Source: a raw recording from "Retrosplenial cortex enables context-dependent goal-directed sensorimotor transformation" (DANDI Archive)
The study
Thirsty head-fixed mice lick for water within 1 s of a 3 ms whisker deflection, rewarded only under one of two background noises; licking after a 10 ms tone is always rewarded. The authors ask how context changes the flow of cortical activity from sensation to movement.

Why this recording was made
It is one of many, here a calcium-insensitive control with a blue laser aimed at one site per trial (probably no ChR2). The marker is tdTomato (line inferred; the file says jRGECO1a), so brightness reflects blood, movement or stray light, not calcium. One panel shows dF/F of the left dorsal cortex through the skull, -2.1% (black) to +5.8% (white), each pixel's 25th percentile in the clip subtracted. Anterior right, lateral up, midline at the bottom; the top right corner is outside the brain. Single cells are not resolved. Pixels are 27.8 µm; picture enlarged 2x. Four 5 s trials are joined, so the picture jumps every 5 s; 0.1 s per frame (5 raw frames averaged), lightly smoothed, no haemodynamic, motion or bleaching correction. Whisker deflections at 1.0 s (pink noise, rewarded), 6.0 s (brown noise, unrewarded) and 11.0 s; tone at 16.0 s. First licks ~1.4, 6.8, 11.5 and 16.6 s; water in trials 1 and 4. Laser for 1 s from each stimulus: just off the left edge (trials 1, 3), x 72%, y 46% (trial 2), x 38%, y 46% (trial 4).

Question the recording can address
Without a calcium signal, does brightness change around stimuli, laser and licking, and if so where and when?

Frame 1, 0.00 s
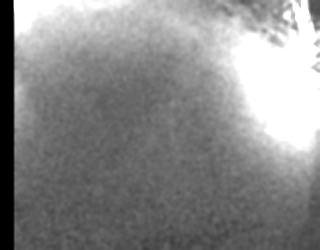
The left dorsal cortex of a thirsty, head-fixed mouse is being viewed through the skull one second before a whisker deflection, which pays off here because pink noise is playing. In mice with calcium indicators, such a deflection excites whisker somatosensory cortex within tens of milliseconds, then whisker motor cortex, and frontal and tongue-jaw motor areas engage as licking begins. Here the neurons may do all this unseen, since tdTomato does not report calcium. What can still alter its brightness is blood: active tissue dilates its arterioles about a second later, and the added haemoglobin absorbs excitation and emitted light, usually dimming the fluorescence. Brain movement, facial movement and stray laser light can add faster changes.

At this moment most of the cortex is fairly uniform, roughly 1% above its own low reference level, with no patch matching a sensory or motor area in its central and medial parts. The anterolateral margin, however, already exceeds the top of the scale, as does the posterolateral corner. No stimulus or laser has occurred, so neither explains this. The streaks beyond the brain edge share the anterior signal, which favours movement or changing reflected light over blood, although one frame cannot settle it.

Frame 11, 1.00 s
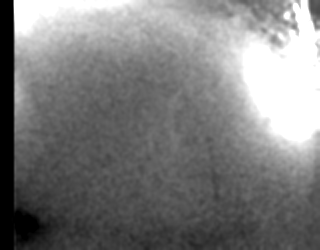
Before any stimulus, venous blood probably surges briefly at the back of the brain. The posteromedial corner dips by almost 1% at 0.3 s, recovers by 0.5 s, then falls from near its reference to below -2% in 0.2 s and is still there at 1.0 s. The midline dims with it by over 1%, and most of the cortex by almost 1% between 0.5 and 0.8 s, so the event is widespread and merely deepest over the large venous sinuses. Arterioles are too slow for the first brief dip; a body movement or strained breath could push blood into the sinuses or shift the brain beneath them. A thin line in anteromedial cortex, probably a vein draining to the midline, darkens at the same time without moving sideways. That fits added blood better than sideways displacement, though a change in brain height is not excluded.

The anterolateral bright region persists but retreats slightly. As the whisker deflection and laser begin, somatosensory cortex shows no distinct patch and the posterior edge no new glow. So this control signal swings by 2-3% locally, and by almost 1% broadly, without a stimulus, a warning for reading later changes.

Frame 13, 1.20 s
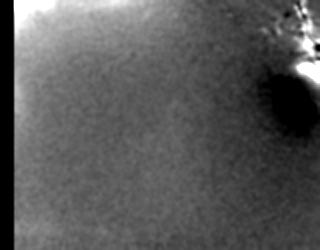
The mouse has probably begun to move its face or body in response to the whisker deflection, about 0.2 s before its first lick. Over 0.2 s, anterolateral frontal cortex falls from above the scale to below -2%, shrinking to a small bright island at 1.1 s before inverting, and the adjoining anterior cortex dims more weakly. Arteriolar dilation is too slow for a swing of over 8 percentage points, and tdTomato cannot report silenced neurons. The streaks beyond the brain edge fade too, favouring tissue shift or changed light from the moving face; whisking, jaw opening or a startle could each do this. With a calcium indicator, the same dimming could pass for frontal inhibition before licking.

The posteromedial dark spot has gone by 1.1 s, and the thin anteromedial line fades, so the earlier disturbance has reversed. Whisker somatosensory cortex shows no distinct patch, and the posterior edge no laser glow. One trial cannot prove that the deflection triggered the change.

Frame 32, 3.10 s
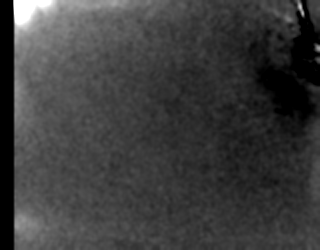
The mouse is now in its licking bout, with water available, and two processes probably overlap. The fast one is movement: the frontal dark area spreads along the lateral margin by 1.8 s while the midline and posteromedial corner brighten. It then swells at 2.0, 2.3 and 2.8 s and shrinks between, vanishing at 3.0 s, when the frontal margin turns slightly bright before darkening again at 3.1 s. Vessels do not fill and empty that quickly, whereas licking and chewing are among the strongest causes of brain movement within the skull (PMC12119086). Single tongue strokes are too quick to be separated here. The opposite signs at the two ends and the darkening of streaks outside the brain fit movement.

The slower one is a fall of over 1% across central cortex between 1.8 and 2.4 s, only partly recovered by 3.1 s. It starts before the laser ends at 2.0 s and passes that moment without a step, so loss of diffuse laser light is unlikely. Its timing suits arterioles dilating with arousal and licking, adding absorbing blood, although displacement could contribute. Whisker cortex still shows no distinct patch.

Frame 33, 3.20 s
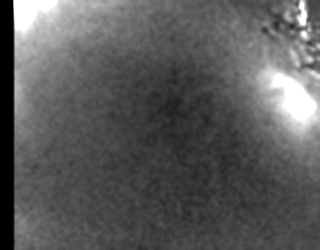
The mouse has probably shifted its jaw, face or body again, because the anterolateral frontal margin swings from below -2% to above the top of the scale in 0.1 s. The bright patch fills nearly the same spot as the dark one, with a halo fading into neighbouring cortex, and the streaks beyond the brain edge brighten with it. A rise of at least 8 percentage points is far too fast for vessels to constrict or clear blood, and the laser has been off for over a second. Tissue displacement or light reflected from the moving face remains likely; a lick stroke is one candidate, but licks are not shown here. The patch sits almost 1 mm in front of and lateral to the mapped tongue-jaw motor site, whose own signal rises by about 1%. With a calcium indicator, even that spill could pass for a motor burst.

Central cortex stays dim through the reversal, so its slower change is largely separate from the fast one, which fits added blood.

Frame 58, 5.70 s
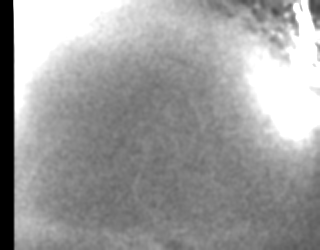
The mouse has probably stopped its vigorous licking and settled. The anterolateral frontal margin stays above the top of the scale for the rest of trial 1, widest around 3.8-4.3 s, instead of swinging dark again. The same margin was bright before the first whisker deflection, so the jump at 3.20 s now looks more like the start of a return to a resting face or brain position than a lick stroke.

Central cortex regains over 0.5% by 3.5 s and drifts towards 0.5% by 4.9 s. The laser was off throughout; arterioles narrowing after arousal and licking would fit, though movement could contribute to the early part. Bright lines, probably veins draining to the midline, stand out from about 3.4 s to the end of the trial. They may hold less blood, as large draining veins do at the onset of running (PMC11931294), or lie at a changed depth. At 4.0-4.1 s the posteromedial corner plunges by about 5%, to about -2%, and rebounds in 0.2 s, dimming central cortex slightly, more like a breath or body movement than arterioles.

The further brightening to nearly 2% by 5.7 s, with a wider posterolateral bright zone, belongs to trial 2, which began at 5.0 s. It reflects a different starting state, not continued recovery, and precedes both deflection and laser.

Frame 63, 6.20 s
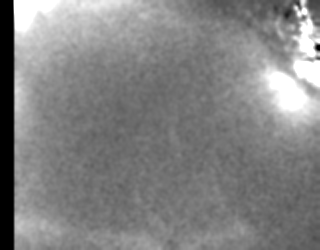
The mouse has probably moved its face or body in response to the second whisker deflection, even though brown noise makes this one unrewarded. The anterolateral frontal patch stays above the scale and fairly stable until 5.9 s, begins to retreat at 6.0-6.1 s, then collapses to a small island by 6.2 s, much as it did at 1.1 s in trial 1. A second fall so close to the deflection strengthens the case that the stimulus triggers it. The first lick is 0.6 s away, so whisking or a startle fits better than a tongue stroke. Arteriolar dilation is again too slow.

The bright posterolateral zone shrinks over the same interval and central cortex dims slightly, while parts of the midline brighten a little. Opposite changes at separate edges favour brain displacement or altered light over a local cortical response.

The laser now targets anterior cortex, yet no bright spot appears there, so strong local stray light is unlikely. Whisker cortex shows no distinct patch.

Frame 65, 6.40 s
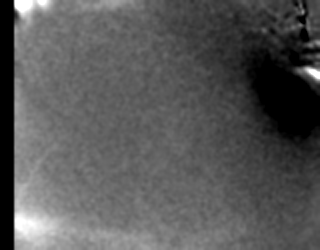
The mouse has probably moved its face or jaw into the posture that precedes licking, although its first lick is still 0.4 s away. Anterolateral frontal cortex loses its bright island by 6.3 s, leaving a weak dark spot, then falls below -2% over a broad area by 6.4 s. The reversal is again too fast for arterioles. In trial 1 the same inversion came 0.2 s after the deflection, with a lick at 1.4 s; here both are later. That hints at a link to the forthcoming lick rather than a fixed-latency startle, though two trials cannot settle it.

The posteromedial corner brightens as the frontal margin darkens, and a faint vessel-like line appears in posterior cortex. These opposite changes fit a tilt or shift of the brain. The dark area lies beside the current laser site, but trial 1 produced it with the laser aimed elsewhere, so laser light is an unlikely cause. Whisker cortex still shows no distinct patch.

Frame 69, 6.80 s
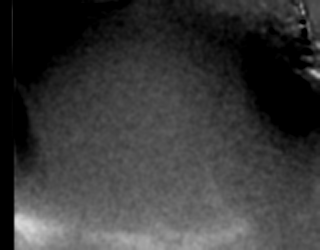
The mouse is probably opening its jaw and extending its tongue toward the spout, a false alarm because brown noise signals no reward, with the first lick near 6.8 s. The posterolateral cortical margin falls from above the scale to below -2% by 6.5 s, and this darkness spreads at 6.7 s, when the posterior edge joins it. The frontal dark area also peaks at 6.7 s and shrinks by 6.8 s, too fast for vessels. The midline stays brighter throughout, so the contrast now looks lateral against medial, suggesting a sideways roll or changed lighting more than the front-to-back opposition stressed earlier. Jaw muscles along the lateral skull could contribute, but this is a guess.

Central cortex also dims by over 0.5%. The laser is still on, so its switching off cannot explain this. Early arteriolar dilation may contribute, but the speed favours movement or lighting. Whisker cortex shows no distinct patch.

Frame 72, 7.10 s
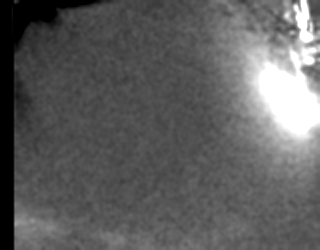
The mouse has probably begun to close its jaw or return its face to rest soon after its first, unrewarded lick. Anterolateral frontal cortex rises from below -2% to modestly above its surroundings by 6.9 s, then exceeds the scale at 7.0 s and over a wider area at 7.1 s. The posterolateral dark zone retreats at the same time, while the midline and posteromedial brightness fade. This joint reversal supports a brain or head shift, or a lighting change, rather than local neural activity or arterioles, which cannot act so fast. The steady rise over 0.3 s outlasts a typical mouse lick cycle of about 0.15 s, favouring posture over one tongue stroke.

In trial 1, with water, the return came about 1.8 s after the first lick; a short bout without water could explain the earlier return here. The rise starts before the laser ends at 7.0 s and continues afterwards, so laser light is unlikely. Central cortex barely changes and remains dimmer than before the deflection.

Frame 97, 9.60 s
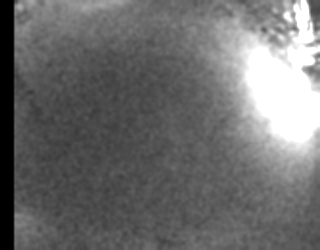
The mouse has probably held a resting face and head posture since its brief unrewarded lick. The anterolateral frontal margin stays above the scale, swells to its widest at 8.8 s and shrinks again, but never inverts as it did before and during licking. Small posture or whisker movements could produce that swelling. The posterolateral dark zone is mostly gone by about 7.6 s, leaving a slightly bright lateral rim.

As movement subsides, a rhythm emerges: the posteromedial corner, and more weakly central cortex, brightens and dims about twice a second from 7.4 to 9.6 s, on a slow decline from about 2% to 1%. Calm awake mice breathe at about 2.5 Hz (PMC6893036), so breathing probably alters venous filling or brain position; a faster heartbeat, undersampled here, is less likely but not excluded.

Central cortex stays near 0.5%, more than 1% below its level before the deflection. The lateral margin is also only partly restored, at about 1% instead of about 4%, so an incomplete return to the starting posture fits at least as well as lingering arousal-related blood. Whisker cortex shows no distinct patch.

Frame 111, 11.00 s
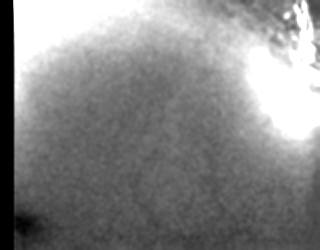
The mouse starts trial 3 in a different posture or blood-volume state. Trial 2 ends with a shift of its own: the posteromedial corner dips at 9.7-9.8 s and rebounds at 9.9 s, while the posterolateral corner jumps from about 1% to 5%, probably a late posture change. The much larger step at 10.0 s falls across the trial join and cannot be read as one continuous response.

In trial 3 lateral cortex is bright, and the posteromedial corner begins below -2% and stays between about -1% and -2%, the reverse of the pattern during licking in trial 2. One repeated roll or lighting change, with opposite signs at rest and licking, could produce both. Thin lines in anteromedial cortex, probably veins draining to the midline, are dark throughout, deepest at 10.5 s and about a third weaker by 11.0 s. They darken in place, without a bright flank on one side, so extra venous blood or a change in brain height fits better than sideways displacement.

Central cortex is again near 1%, so steady bleaching cannot explain its earlier dimness alone. The posterolateral glow precedes the laser, so laser light did not cause it.

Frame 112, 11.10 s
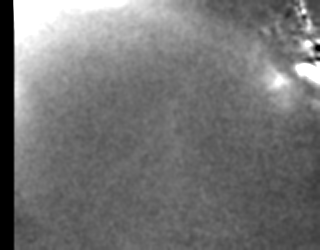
The mouse has probably begun moving its face or body in response to the third whisker deflection, about 0.4 s before its first lick. Anterolateral frontal cortex collapses within 0.1 s from a broad patch above the scale to a small island, as it did after both earlier deflections. Three falls at this moment make coincidence unlikely and strengthen the case for a stimulus-triggered movement, probably whisking or a startle, since arterioles could not act so fast.

The posteromedial dark spot disappears at the same time, as in trial 1, and the posterolateral bright zone shrinks. Beyond the brain edge, fine dark and bright features now sit side by side, as expected if textured tissue or its reflections shifted. Together these favour displacement or altered light over a local cortical response.

Central cortex barely changes, and whisker cortex shows no distinct patch. The laser is now aimed just behind the view, yet the nearby posterior edge does not brighten, arguing against strong stray light.

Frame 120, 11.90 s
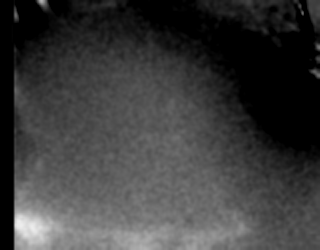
The mouse has probably moved from a stimulus-triggered face or body movement into jaw and tongue movement for licking, which begins near 11.5 s and earns no water. The anterolateral frontal margin shows a small dark spot by 11.2 s and a broad area below -2% by 11.4 s; from 11.6 s the darkening spreads along the lateral margin, covering it to the posterolateral corner by 11.9 s. Medial cortex instead becomes relatively bright, again fitting a sideways roll or altered lighting.

Frontal inversion came 0.2-0.4 s after all three deflections, so the stimulus sets its timing. Yet in another session of this mouse the same inversion came about 0.4 s before an unprompted lick, and in a third no frontal collapse followed a deflection the mouse ignored. The movement therefore probably belongs to preparing to lick rather than to touch itself. Mice in a related whisker task also move tongue and jaw before licking on hits but not on misses (PMC8285666).

The posteromedial corner brightens near the laser, but was not bright at 11.1 s with the laser on, and brightened in trial 2 with it elsewhere. Central cortex dims by about 0.5%, perhaps partly through early dilation; whisker cortex shows no distinct patch.

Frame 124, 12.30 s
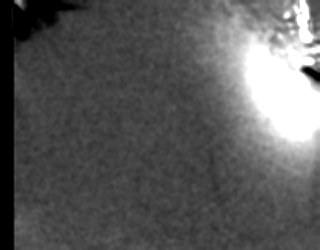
The mouse has probably closed its jaw or returned its face toward rest about 0.5 s after its first, unrewarded lick. The anterolateral frontal margin rises from below -2% to a modest bright spot by 12.0 s, exceeds the scale at 12.1 s and widens at 12.3 s, while the lateral darkness lifts and medial brightness fades. Arterioles cannot act so fast. Laser offset at 12.0 s coincides, but in trial 1 the frontal area stayed dark for most of the second after offset.

The posterolateral corner then flips from bright at 12.2 s to below -2% with a ragged edge at 12.3 s, while the frontal margin stays bright. One roll cannot explain both; local muscle movement or shadowing probably contributes.

Central cortex dims by roughly 0.8% on a steady slope that began near 11.6 s and shows no step as the laser ends. That fits blood filling better than lost laser light, although displacement may contribute. A thin, dark line, probably a vein, reappears anteromedially.

Both unrewarded returns now precede trial 1's rewarded one, which fits shorter bouts without water.

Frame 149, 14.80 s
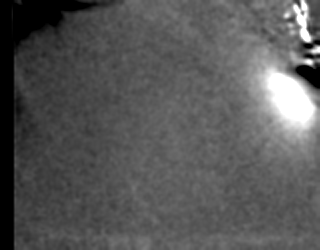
The cortex probably fills with extra blood after whisker deflection and licking, then clears it. Central cortex dims by a further 1% to its darkest around 12.9 s, about 2 s after the deflection and over 2% below its level then, and regains about 1.5% by 14.0 s. As it darkens, thin dark lines, one bending and branch-like, cross anteromedial, central and posterior cortex. They are probably surface veins converging on the midline. They fade by 13.6 s and turn faintly bright by 13.8-14.0 s, changing in place rather than shifting sideways. Veins filling and then emptying would do this, though a change in brain height could too. The dimming is widespread rather than centred on whisker cortex, so arousal or movement is a likelier drive than the touch alone.

The frontal patch shrinks as central cortex recovers, mostly between 13.7 and 14.1 s, so posture or lighting may contribute. The posterolateral corner stays dark, suggesting a lasting local shift. The laser was off throughout and cannot explain the dimming or its recovery.

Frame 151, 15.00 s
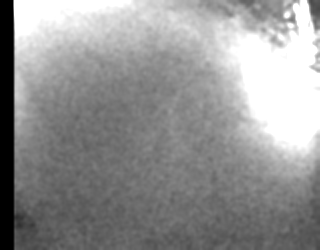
The mouse begins trial 4 in a new posture and probably with less cortical blood than at the end of trial 3, so the large step at 15.0 s crosses the trial join and is not a response. Trial 3 itself ends quietly, with only slight posterior and posteromedial dimming by 14.9 s.

Trial 4 opens with a much wider anterolateral frontal patch above the scale, a posterolateral corner that is bright instead of below -2%, and central cortex about 1% brighter. Trials 2 and 3 also opened with bright frontal and posterolateral margins, so this is probably a recurring waiting posture that licking disrupts. Less absorbing blood in a calmer mouse could raise central cortex, but reflected light or recovery of tdTomato between trials could too. The posteromedial spot is only mildly dark, unlike in trial 3.

The tone and laser come a second later, so neither causes this pattern. Simple before-and-after comparisons would therefore start from an unusually bright baseline.

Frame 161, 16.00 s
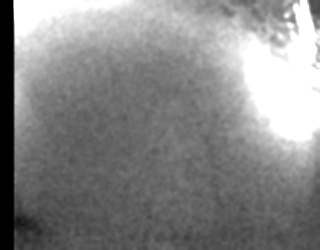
The waiting mouse largely holds its posture before the tone. The anterolateral frontal margin stays above the scale throughout, without the inversion that followed each whisker deflection, which supports linking those inversions to the stimulus or the movement it evoked. The patch loses a little at its edges from 15.0 to 16.0 s, and the fine texture beyond the brain edge changes slightly, so a small face movement may be starting. Whether this precedes the tone or is an early response to it cannot be resolved here.

The posteromedial spot darkens briefly at 15.3 s, lightens by 15.6-15.7 s, then darkens by about 1% at 15.9 s, just before the tone, and is already lighter at 16.0 s. Waxing and waning within a few tenths of a second could be breathing altering venous-sinus filling or brain position.

Central cortex dims by about 0.5%. Slight blood filling, posture drift or early bleaching could each contribute. No glow marks the laser's new central target so far.

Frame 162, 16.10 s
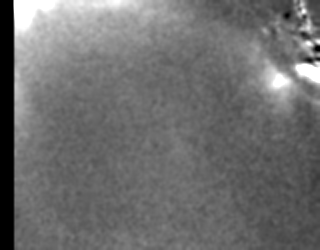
The mouse has probably begun moving its face or body in response to the tone, about half a second before its first lick. Within 0.1 s, the anterolateral frontal margin collapses from a broad patch above the scale to a small island, while the bright features beyond the brain edge break into neighbouring dark and bright fragments. Shifting tissue or reflections fit this better than arterioles, which are far too slow.

The posteromedial dark spot disappears and the lateral margin dims, as after the third whisker deflection. Since a tone produces nearly the same pattern, whisker touch is not required. Laser onset also accompanies all four stimuli, but in another session of this mouse a laser trial with no stimulus and no lick left the margin bright, so a reaction to light alone is unlikely. In that session the margin also collapsed about 0.4 s before a lick with no stimulus. A movement preparing the lick, which the tone or deflection starts, therefore fits better than a startle to either stimulus.

Central cortex barely changes, and no bright spot marks the laser's central target, arguing against strong local stray light.

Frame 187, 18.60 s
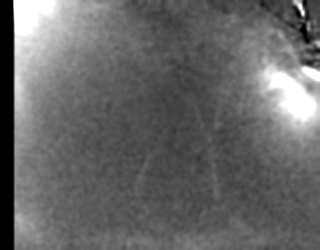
The mouse probably makes a brief face and jaw movement around its first lick, then a larger, longer one while drinking its reward. The anterolateral frontal margin is below -2% at 16.5 s and briefly bright again by 16.9 s. Darkness then spreads over the frontal and lateral cortex by 17.4 s and peaks near 17.7 s, before the frontal patch exceeds the scale at 18.6 s. Trial 1 also stayed mostly dark until about 2 s after its stimulus, so prolonged darkening fits water consumption, though only two trials are rewarded. Laser offset at 17.0 s cannot explain dimming that deepens and reverses afterwards.

Central cortex drops about 2.5% from 16.9 to 17.8 s, then regains about 1% between 18.2 and 18.6 s, too fast for blood alone. This weakens my 3.20 s separation of central from fast changes. From 18.0 s, forked and curved lines emerge bright in the very places where trial 3's were dark. They are probably the same veins, now holding less blood or lying at a changed depth, since they show no sideways shift. Vein filling therefore does not simply follow the central dimming. Neither whisker cortex nor the laser target shows a distinct patch.

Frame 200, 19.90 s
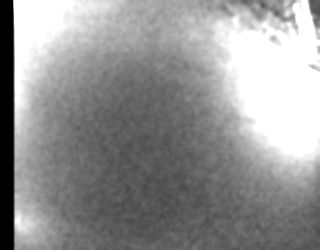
The mouse has probably finished drinking and resumed its waiting posture, in two steps. The anterolateral frontal margin keeps only a modest patch above the scale until 19.0 s, then expands abruptly by 19.2 s to a breadth like that before the tone, and is wider still by 19.9 s. The posterolateral margin also widens, while midline brightness fades, reversing the lateral-medial contrast seen during licking. Such a step is too fast for vessels, and the laser ended two seconds earlier. The bright vein-like lines fade between 18.9 and 19.4 s, as if the veins refill or the brain returns to its earlier height, and partly reappear by 19.7 s.

Central cortex falls by about 0.7% after 18.9 s while the frontal margin brightens, regains about half by 19.9 s, and stays dimmer than before the tone. Lingering blood could explain this, so a slow central component remains possible; bleaching or incomplete realignment could too. The posteromedial corner dips by almost 3% at 19.4 s and rebounds in 0.1-0.2 s, resembling its earlier brief swings.

Across the four trials, calcium-independent brightness changes most at the frontal and lateral margins, around stimuli and licking, without a distinct patch in whisker cortex or at the laser targets.

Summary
A thirsty mouse detecting a whisker deflection or tone would normally pass activity from sensory to frontal and tongue-jaw motor cortex, but tdTomato cannot report that. What varies here is probably tissue position, lighting and blood. Before stimuli, the anterolateral frontal margin is bright, probably in a waiting posture (0.0, 5.7 and 15.0-16.0 s). It collapses within 0.1-0.2 s of all three deflections and the tone, then inverts below -2% before or around licking. Lateral cortex darkens while medial cortex brightens, suggesting a roll of the brain or changed light from the moving jaw and face; licking is a known strong cause of brain movement (PMC12119086). Frontal brightness returns at 3.2, 7.0 and 12.1 s and, after a brief return at 16.9 s, at 18.6 s. These changes are too fast for arterioles. Central cortex also dims more slowly, by over 2% to its darkest near 12.9 s in trial 3, recovering by 14.0 s, which suits blood filling and clearing, although movement contributes elsewhere, notably in trial 4.

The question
Yes, brightness clearly changes without a calcium signal, though the causes are only partly separated. The largest swings, at least 8 percentage points, lie at the anterolateral frontal margin, almost 1 mm from the tongue-jaw motor site, which itself swings by several percent; smaller or later ones lie along the lateral and posteromedial edges. The falls at 1.1-1.2, 6.1-6.4, 11.1-11.4 and 16.1-16.5 s follow stimuli; 1.8-3.1, 6.7-6.8, 11.6-11.9 and 17.4-17.8 s show changes around licking. Whisker cortex and the laser targets show no distinct patch, and the central dimming has no step at laser offset at 2.0 or 12.0 s. In other sessions of this mouse, one laser trial without stimulus or lick left the margin bright, one unprompted lick was preceded by the same collapse, and one ignored deflection was not followed by it. A movement preparing the lick is therefore the likeliest cause. Those are single trials, and face movement and blood were not measured separately. Unstimulated swings and changing baselines (0.7-0.8, 4.1, 10.0 s) also complicate comparisons.

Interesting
1. The frontal and lateral darkness lasts longer in the two rewarded trials, returning about 2.2 and 2.6 s after the stimulus against 1.0-1.1 s in unrewarded trials. Another session of this mouse agrees (two rewarded trials about 2.4 s, one unrewarded about 0.9 s after the collapse), though a second mouse also darkened for over 1 s without a recorded lick. Drinking could prolong jaw movement, so an artefact could resemble reward-related frontal suppression. Confidence is moderate. Face video and every lick time, with water omitted on some trials, would test it.

2. The posteromedial corner darkens and recovers within tenths of a second (0.3, 4.1, 15.3 and 15.9 s), and cycles about twice a second while the mouse is still (7.4-9.6 s), near the 2.5 Hz breathing of calm mice (PMC6893036). Breathing could fill venous sinuses or shift the brain beneath them. Confidence is moderate for the rhythm, low for the cause, since an undersampled heartbeat could mimic it. Respiration recording with faster reflectance imaging would separate these.

3. The same branching lines, probably veins draining to the midline, are dark before the third deflection and during trial 3's dimming but bright late in trials 1 and 4, without moving sideways. Veins may fill and empty partly independently of the tissue; large draining veins lose blood early when mice run (PMC11931294). Confidence is moderate that the vessels are the same, low for the cause, since brain height could also change. Isosbestic reflectance, pupil recording and depth tracking would test it.

